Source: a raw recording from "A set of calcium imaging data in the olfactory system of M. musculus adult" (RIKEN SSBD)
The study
The authors use two-photon GCaMP imaging in living adult mice to record sensory neurons, their axon terminals in glomeruli, and mitral/tufted cells, comparing activity during nasal airflow (natural breathing, artificial sniffing or continuous flow) and during odors at several dilutions.

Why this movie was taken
It is one recording of that collection, with benzaldehyde at 1:10000 under continuous airflow; a companion has periodic airflow (one artificial sniff per 0.6 s). Odor, airflow and cell type (mitral/tufted dendrites in glomeruli) are inferred; the GCaMP variant is not recorded. Both panels show the same 509 x 24 µm strip (0.66 µm per pixel, enlarged 3x). Top, gray: fluorescence, brighter with higher calcium. Bottom: dF/F against the 41-46 s mean, 4 µm blur; black no change, red +30%, yellow +80%, white +150% or more, blue -25%, cyan -50%. 188 frames, 0.106 s apart, each the mean of 3 scans, cover 41.0-60.8 s of a 315 s recording. Odor onset near 48 s (first of six presentations) is inferred from other trials' signals; the odor may be pulsed. Motion and bleaching are uncorrected; detector offset is not subtracted.

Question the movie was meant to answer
Does fluorescence change along the strip around the presumed odor time under continuous airflow, and if so where, when and in which direction?

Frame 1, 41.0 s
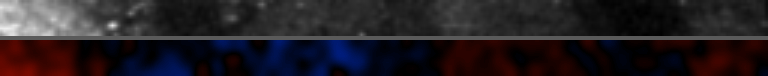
The strip probably crosses the glomerular layer of the olfactory bulb in a living mouse. Here, sensory neurons expressing the same odorant receptor send their axons into shared glomeruli and release glutamate onto the apical dendrites of mitral and tufted cells. Local periglomerular and short-axon cells shape that input, partly through inhibition, so an odor can raise or lower activity in a given glomerulus. GCaMP, presumably in the mitral/tufted dendrites, reports their calcium, a slow readout of spiking and synaptic drive. Other work shows that sensory neurons also respond to airflow pressure, so sniffing alone can pace these cells. Continuous flow removes most of that rhythm, and the experiment asks what dilute benzaldehyde then does.

About 7 s before the presumed odor, the dendrites are already unevenly active. The brightest neuropil, at one end, is probably a glomerulus, with small bright spots beside it that may be dendrites or cell bodies; dimmer patches farther along may be other glomeruli, separated by dark, weakly labelled tissue. The bright end and two dimmer patches sit modestly above their own baseline while the stretch between them sits slightly below. This suggests spontaneous fluctuation that differs between glomeruli, although brain motion or noise in dim tissue could contribute. Resting brightness also reflects GCaMP expression, so it does not rank activity.

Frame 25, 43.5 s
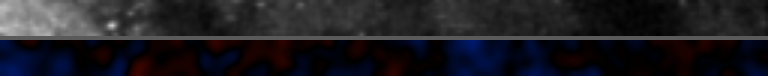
The dendrites stay at rest, with calcium flickering around baseline and no sustained rise or fall in any glomerulus, as expected before the presumed odor. The uneven pattern at 41.0 s was momentary: the bright end glomerulus has slipped from modestly above its mean to slightly below, after crossing it several times, and the next dim patch reversed from below to above around 42.3 s, then settled within about 0.4 s.

These swings are weak, but some fill a whole patch and stop near its edges, and neighboring patches do not rise and fall together. That fits mitral/tufted dendrites sharing input within one glomerulus, probably through spontaneous sensory release and local dendritic excitation, and it weakens pixel noise as the sole explanation. The bright spots hold their places, so sideways motion is small; slight depth shifts with pulse or breathing remain possible. An odor response would have to outlast or exceed this flicker.

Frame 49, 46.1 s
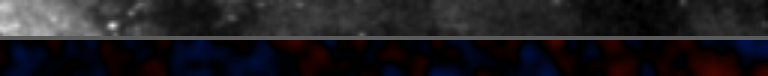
The mitral/tufted dendrites remain at rest, and no glomerulus begins a lasting rise or fall. The bright end glomerulus makes its largest swing so far, from about 11% above its mean at 43.8 s to about 10% below at 44.3 s. It is back to about +5% at 45.2 s, low again at 45.6 s and near its mean at 46.1 s. Its two halves move together while the bright spots beside it keep their place and brightness, so calcium is probably changing across the glomerulus as a unit, and pixel noise or brain motion explains less.

The patch bordering the dark far-end gap also reverses several times, by only 3-6%. It matches the bright glomerulus at 44.3 and 45.1 s but stays near its mean at 43.8 and 45.6 s, when the bright one is high and then low, and the patch midway along hardly changes. One common drive therefore fits poorly; glomerulus-specific spontaneous input is more likely. The far-end patch is weakly raised from 45.7 to 46.0 s, but it made a similar brief rise near 44.2 s, so this is not yet a response.

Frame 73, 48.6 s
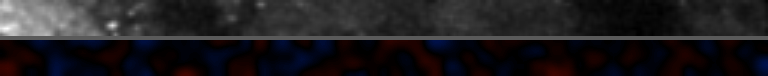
The mitral/tufted dendrites show no odor response by 48.6 s, just past the presumed onset: no glomerulus makes a lasting rise or fall. The bright end glomerulus keeps swinging, to about -10% at 47.1 s and about +12% at 48.4 s, its highest so far, but it is back at its mean by 48.6 s. The patch bordering the dark gap dips about 5% at 46.5 s, rises briefly by about 11% at 47.0 s while the bright glomerulus falls, dips again at 47.4 s and is near baseline by 48.2 s. The midway patch stays within about 3% of its mean.

These opposite swings fit separate spontaneous input or lateral inhibition between glomeruli better than one shared drive. The bright spots stay steady, so brain movement is a weaker explanation. The brief rise at 48.4 s is confined to one glomerulus and gone within 0.2 s, so it looks like resting fluctuation.

The silence does not yet mean benzaldehyde is ineffective. Odor must still reach the epithelium, and sensory transduction, synaptic transmission and GCaMP each add delay; the onset time is itself inferred.

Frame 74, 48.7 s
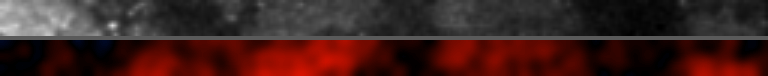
Several glomeruli now seem to begin a shared excitation: within one 0.1 s frame, calcium rises by nearly 20% in the patch midway along, with local spots above that, and by roughly 10% in the next patch, the far-end patch and the dim tissue beyond the bright spots. Each of these areas was at its mean at 48.6 s, and a simultaneous rise in all of them exceeds the earlier flicker, which was patch by patch. The bright end glomerulus stays near its mean, and the dark gap before the far-end patch changes little.

Benzaldehyde has probably reached the epithelium, and sensory axons are releasing glutamate onto mitral/tufted dendrites in glomeruli whose receptors it activates. The unmoved bright glomerulus may receive weak input or be held back by inhibition. Near-simultaneous onset fits odor-driven input arriving together better than spontaneous release. A sudden depth shift could also brighten several patches, although the bright spots hold their places. A single frame cannot settle this; a response should persist, unlike the earlier dips.

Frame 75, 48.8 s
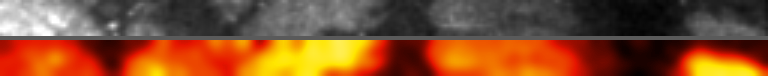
The excitation is confirmed and growing steeply: within 0.1 s, calcium climbs from nearly +20% to about +70% on average in the patch midway along, with parts above +90%. The core of the far-end patch reaches a similar level while its edge lags well behind, and the next patch and the dim tissue beyond the bright spots rise to roughly +45%. The bright end glomerulus, near baseline a frame ago, now joins at about +35-40%. It was therefore late by no more than about 0.1 s, not unresponsive or held back as I suggested.

The rise fills most patches and stops at their edges, while the gaps between them change by 10% or less. That fits synchronous sensory input driving mitral/tufted dendrites glomerulus by glomerulus, probably amplified by glutamate spillover and dendritic coupling within each one. A depth shift is now an unlikely main cause. The bright glomerulus's short lag could reflect weaker receptor affinity or early inhibition. So many responders suggest broad recruitment, though an airflow change at valve opening could contribute.

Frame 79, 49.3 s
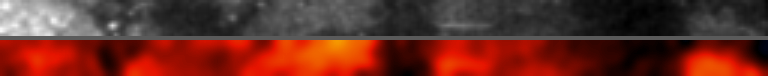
The glomeruli reach a shared peak and are already switching off. Calcium climbs until 48.9-49.0 s, passing +100% in the midway patch and the core of the far-end patch and about +70% in the bright end glomerulus and next patch. It then falls everywhere within about 0.2 s, leaving roughly +40% in the two strongest and +20-25% in most others. The bright glomerulus peaks with the rest, so its earlier lag says little about early inhibition.

Because every responder falls together, mitral/tufted firing has probably dropped sharply, through a shared loss of sensory drive, such as the end of an odor pulse, or inhibition recruited across glomeruli by periglomerular, short-axon and granule cells. This movie cannot yet separate these. A fall this quick suggests a fast indicator.

A thin process at the near edge of the next patch stays distinct as the surrounding neuropil fades; it may be a dendrite. By contrast, the brightest of the small spots barely changes, so it probably does not take part in the response.

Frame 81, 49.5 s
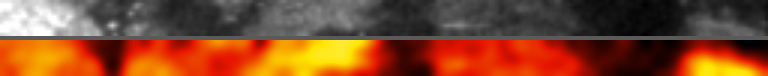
The glomeruli are driven a second time. Calcium eases slightly further in most patches at 49.4 s, with the next patch down to about +15%, although the bright end glomerulus has already turned slightly upward. Within one 0.1 s frame it then jumps to about +65% in the midway patch and about +80% in the core of the far-end patch, about +50% in the bright end glomerulus, and about +35% in the next patch. So the fall I called switching off was a trough between two bursts, not the end of the response.

The same patches respond, and the gaps stay near baseline. That fits a renewed volley of glutamate from the same sensory axons better than spontaneous activity. The bright glomerulus leads slightly this time, so its first lag was probably incidental. The two rises lie about 0.65 s apart. Pulsed odor, residual breathing or inhibition that builds and then releases could each set that interval; a regular third burst would favor a paced drive.

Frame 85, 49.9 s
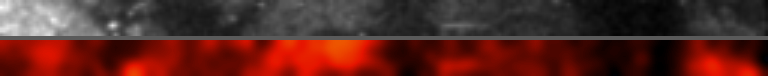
The second volley peaks and ends much as the first did. Mitral/tufted calcium climbs to about +90-100% in the midway glomerulus and the core of the far-end one, +60% in the bright end one and +50% in the next patch at 49.6 s, holds near there at 49.7 s, then falls everywhere within 0.2 s. By 49.9 s, only about +30% remains in the midway glomerulus and +15-20% in most others.

The dendrites probably receive glutamate for only 0.2-0.3 s per cycle, with firing then dropping sharply and calcium cleared before the indicator could build up to a plateau. The two peaks lie about 0.6 s apart. The second is 10-15% smaller in most patches and nearly 30% smaller in the next patch, so some adaptation or growing inhibition is already possible. In the companion recording with one artificial sniff per 0.6 s, the same strip also gives two peaks, at almost the same times. Odor or airflow delivery therefore probably sets the interval, rather than the animal's breathing, although recurrent inhibition could still shape each fall. The gaps barely brighten and fine structures hold their places, so bulk motion is a poor explanation.

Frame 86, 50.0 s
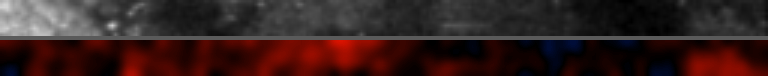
The mitral/tufted dendrites keep shedding calcium after the second volley, and the trough is now deeper than the one between the two bursts. Within 0.1 s, the bright end glomerulus drops from about +20% to about +5%, and the next patch is essentially back to rest. The midway and far-end glomeruli, which reached the highest local peaks, still hold about +10-20%, compared with about +30-40% in the first trough.

The dendrites are therefore clearing calcium between volleys rather than accumulating it, so sensory drive has probably nearly stopped and little sustained firing remains. The residue in the two strongest glomeruli may reflect their larger peaks and a somewhat slower fall. Tissue between the next patch and the far-end gap dips slightly below its mean; this could be lateral inhibition, but it is no larger than the resting flicker in dim tissue. If the drive repeats at the same 0.6-0.65 s spacing, a third rise should begin about now.

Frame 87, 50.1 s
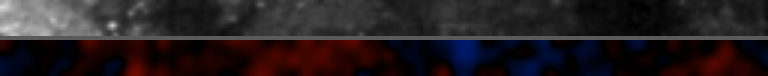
The mitral/tufted dendrites have almost finished clearing the calcium from the second volley, with no third rise yet. In the midway and far-end glomeruli, calcium drops from about +10-15% to roughly +5% on average within 0.1 s, so each 0.1 s step since 49.9 s has removed about half of what remained. That steady decline is what calcium extrusion and GCaMP unbinding would give once firing has nearly stopped, with no sign of fresh glutamate input.

The bright end glomerulus is now at its mean. The next patch, at rest a frame ago, averages a few percent below baseline and somewhat lower in places, and the weak dip noted beyond it persists. Inhibition from periglomerular or granule cells outlasting the excitation could suppress spontaneous firing there, but the dips are patchy and comparable to the resting flicker, so an undershoot is not established. A paced drive at the earlier spacing should be starting its third rise at this moment.

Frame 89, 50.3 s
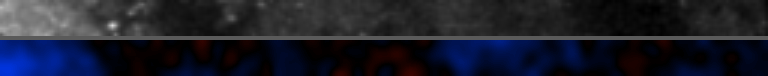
The glomeruli have gone from clearing calcium to dropping below their resting level, most clearly at the bright end. That glomerulus was near its mean at 50.1 s. It falls to about -7% in the next 0.1 s, then to about -14% by 50.3 s, a little deeper than its lowest resting dip before the odor (about -10%). The decline spans the whole patch and stops at its edge, while the bright spots beside it stay bright and in place. The next patch also averages about 6% low across most of its width, so the undershoot I doubted is better supported, and a depth shift is less likely.

Mitral/tufted dendrites probably fire spontaneously at rest, and something now suppresses that activity: periglomerular or granule-cell inhibition recruited by the volleys, post-burst hyperpolarization, or reduced tonic input from sensory axons. The midway and far-end glomeruli only return to baseline, perhaps because calcium from their larger peaks still lingers.

No third rise has begun, although one at the earlier 0.6-0.65 s spacing was due about 0.2 s ago; this delay alone does not rule out a slower or irregular drive.

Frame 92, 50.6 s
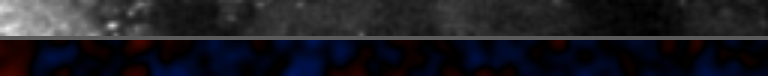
The dendrites come out of the undershoot and return to rest, and the third volley has not arrived. The bright end glomerulus stays about 13% low through 50.4 s, is only about half as low by 50.5 s, and by 50.6 s is slightly above its mean at its outermost part and near baseline elsewhere. The next patch recovers more gradually, from about 7% low at 50.4 s to near its mean at 50.6 s. The midway glomerulus drifts only marginally below its mean.

The suppression therefore lasted about 0.3-0.4 s, probably as inhibition or post-burst hyperpolarization wore off and spontaneous firing resumed. Resting swings were similarly brief, so ordinary flicker may have contributed.

A rise spaced like the first two is now about 0.5 s overdue, which argues against continued regular pacing. The drive was probably a pair of odor or airflow pulses; irregular breathing or a transient recurrent circuit response is less likely but not excluded. The bright glomerulus's small upturn alone is not a new volley.

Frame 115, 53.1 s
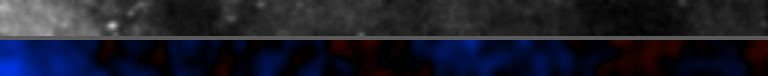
The glomeruli do not fire a third volley. For about 2.5 s after the undershoot, mitral/tufted calcium flickers around rest, with no shared rise like the earlier two. Drive repeating every 0.6-0.65 s should have returned several times, so simple ongoing pacing is now unlikely. A short odor delivery, or a transient response that adapted or was curtailed by inhibition, fits better.

The bright end glomerulus dips to about -10% at 51.0 s, stays weakly low to 51.7 s, rises about 5% above its mean at 52.8 s, then falls across its whole width to about -12% by 53.1 s, lower at its outermost part. This dip, over 3 s after the second volley, weakens my link between the 50.3 s undershoot and inhibition recruited by the bursts.

Beneath this flicker, resting level has slipped slightly in some glomeruli. The bright one and the next patch, which borders the dark gap, average about 3% below their pre-odor means, while the midway glomerulus and the bright spots do not change. Lingering inhibition or reduced tonic sensory input in particular glomeruli is possible, but the change is small and slow drift is not excluded.

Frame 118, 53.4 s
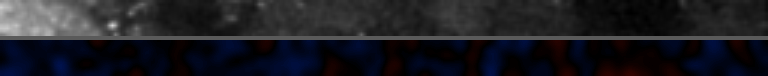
The bright end glomerulus climbs back to rest, with no new volley. Its mitral/tufted dendrites recover step by step, from about -12% on average at 53.1 s, lower at the outermost part, to weakly low at 53.3 s and within a few percent of the mean by 53.4 s, without overshooting. Spontaneous firing and tonic synaptic input have probably returned after a brief lull.

This recovery takes about 0.3 s, much like the one after the 50.3 s undershoot, but no burst came shortly before this dip. That further suggests such dips belong to the glomerulus's resting fluctuation rather than to inhibition recruited by the odor volleys. The graded return is compatible with calcium rebuilding, and the steady bright spots beside it make a depth drift less likely.

The patch bordering the dark gap stays about 5% low until 53.3 s, then loses most of that deficit in the last frame. One frame is too short to say whether its slightly lowered level has ended.

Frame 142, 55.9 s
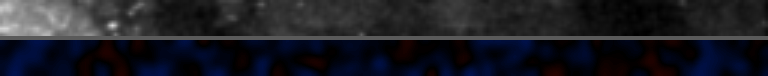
The glomeruli send no third volley, and mitral/tufted calcium stays near rest apart from repeated swings in the bright end glomerulus and a weak, longer dip in the patch bordering the dark gap. The bright glomerulus rises about 5% above its mean at 53.7 s, falls across its whole width to about -12% by 54.0 s and recovers by 54.2 s. It is about 11% low again at 55.1 s, about 5% high at 55.4 s and 11% low at 55.7 s. The patch bordering the gap is about 4-7% low from 54.6 to 55.5 s, then nearly recovers. The midway glomerulus, the strongest odor responder, stays within about 4% of its mean.

The opposite states of the bright glomerulus and the gap-bordering patch near 55.4 s argue against one shared drive or uniform depth shift. Each glomerulus is probably following its own spontaneous input and local inhibition. The bright glomerulus's dips keep returning without preceding bursts, further weakening burst-recruited inhibition as the cause. Its falls still outweigh its rises, leaving its average about 5% low. Bleaching should also dim the midway glomerulus and bright spots, which hardly change, so a local drop in resting calcium is more likely.

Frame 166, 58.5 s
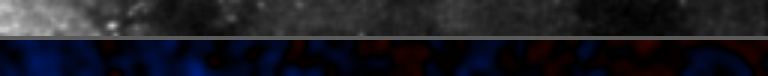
The glomeruli remain at rest, with no third volley almost 9 s after the second, so benzaldehyde's clear effect is still the two brief bursts. Mitral/tufted calcium keeps swinging weakly around its mean. The bright end glomerulus is about 7-8% low at 56.5 and 56.8 s, rises to about +9% at 57.0-57.1 s, falls to about -10% at 57.4 s and -12% at 57.8 s, touches +3% at 58.0 s and is modestly low at 58.5 s. The patch bordering the dark gap is about 5% low at 56.8 s, slightly raised along with the midway glomerulus at 57.6 s, and 5-7% low again from 58.0 to 58.3 s.

Partnerships keep changing: the far-end patch rises slightly while the bright glomerulus and the gap-bordering patch are low at 56.8 s, yet dips with the gap-bordering patch at 58.0 s while the bright one is slightly raised. Separate spontaneous input and local inhibition probably contribute, alongside noise in dim tissue; one common drive is a poor fit. The midway glomerulus, the strongest responder, has the flattest trace of the larger patches, so strong odor drive does not go with strong resting fluctuation.

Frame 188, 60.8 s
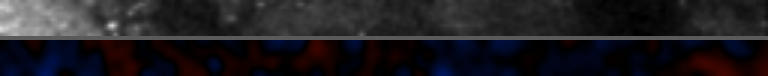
The glomeruli end this stretch at rest, with no third volley over 11 s after the second. The bright end glomerulus is about 7% low at 58.9 and 59.2 s and 8% low at 59.7 s, with small rises of about 4-6% at 59.3, 60.1 and 60.7 s, and settles slightly low. Its average has nearly regained the pre-odor level. The patch bordering the dark gap dips 4-6% at 59.4-59.5 and 60.1 s and still averages 2-3% low, while the midway glomerulus is raised about 5% at 59.4-59.5 s. The far-end patch brightens locally to about +30% at 59.2 s, mostly gone within 0.2 s. It averages only about 6% across the patch and never spreads, so it is probably spontaneous input or noise.

Under continuous airflow, then, what stands out is two shared excitations near the presumed onset. Synchronous sensory glutamate release probably drove the mitral/tufted dendrites, but one presentation cannot separate benzaldehyde from a valve-related airflow change. A slight lowering of resting calcium followed in two glomeruli and persists in one; inhibition or reduced sensory drive could cause it, but neither is established.

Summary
In the olfactory bulb, sensory axons release glutamate onto mitral/tufted dendrites within glomeruli, and local interneurons shape that excitation. From 41.0 to 48.6 s the dendrites, as inferred, stayed near rest, with brief calcium swings of about 10% in the bright end glomerulus and less elsewhere, largely uncorrelated between patches. At 48.7 s calcium began rising in several patches together, and the bright end glomerulus joined by 48.8 s. The midway glomerulus averaged about +100% at 48.9-49.0 s, as did the core of the far-end one, while the bright one reached about +70%. Calcium fell by 49.3 s, rose again in the same patches at 49.5 s, peaked slightly lower at 49.6-49.7 s and largely cleared by 50.1 s. Two short volleys of sensory input probably drove this, with inhibition possibly sharpening each fall. The bright glomerulus dipped about 14% below its mean at 50.3-50.4 s, but dips nearly as deep came later (53.1, 54.0, 55.1, 57.8 s) without preceding volleys. No third volley followed by 60.8 s. Resting calcium then averaged 3-5% low in the bright glomerulus until it recovered near the end, and 2-4% low in the patch bordering the dark gap to the end.

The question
Partly answered. Fluorescence clearly changes near the presumed odor time: it rises twice, at 48.7-49.0 s and 49.5-49.7 s, in the midway, next and far-end patches, the bright end glomerulus and the dim tissue beside it, with much smaller changes in the gaps. The 48.6, 48.8, 49.3, 49.5 and 50.1 s frames show onset, decline, repetition and clearing. A small later decrease is measurable in two glomeruli but not in the midway one or the bright spots. The companion recording with artificial sniffs also sags by a few percent, but there the bright spots dim too, so drift or bleaching is not excluded. Benzaldehyde is a plausible cause of the volleys, but odor timing is inferred, this is one presentation, and a valve-related airflow change is not excluded. Detector offset makes amplitude rankings uncertain.

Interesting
1. The glomeruli fired two volleys, with peaks about 0.6 s apart, then none. In the companion recording, sniffed artificially every 0.6 s, the same patches also peak twice, at the same times within about 0.05 s, although its resting sniff rhythm continues. Delivery of odor or airflow probably sets the pair, rather than breathing or recurrent inhibition; confidence is moderate. Recording respiration and odor concentration at the nose, repeating with blank air, and comparing the remaining presentations would test this.

2. Calcium fell steeply after each peak, losing about half of what remained every 0.1 s late in the second fall, without building to a plateau. Firing probably stopped abruptly, through loss of sensory drive or through inhibition; confidence is moderate. Imaging sensory terminals alongside the dendrites, then blocking GABA receptors locally, would show whether input or inhibition ends each volley.

3. At rest, glomeruli swung separately; near 55.4 s the bright one was raised while the patch bordering the dark gap was low. The two that fluctuate most here are also the two that follow artificial sniffs most strongly in the companion, so residual airflow-sensitive input may contribute. Bulbar neurons can also sustain spontaneous firing when olfactory nerve input is reduced in rats (PMC3166066). Confidence is low to moderate: the swings fill whole glomeruli while the bright spots stay steady, which weakens noise and brain movement. A calcium-insensitive marker imaged alongside, recording with the nostril closed, and blockade of glutamate receptors would test it.

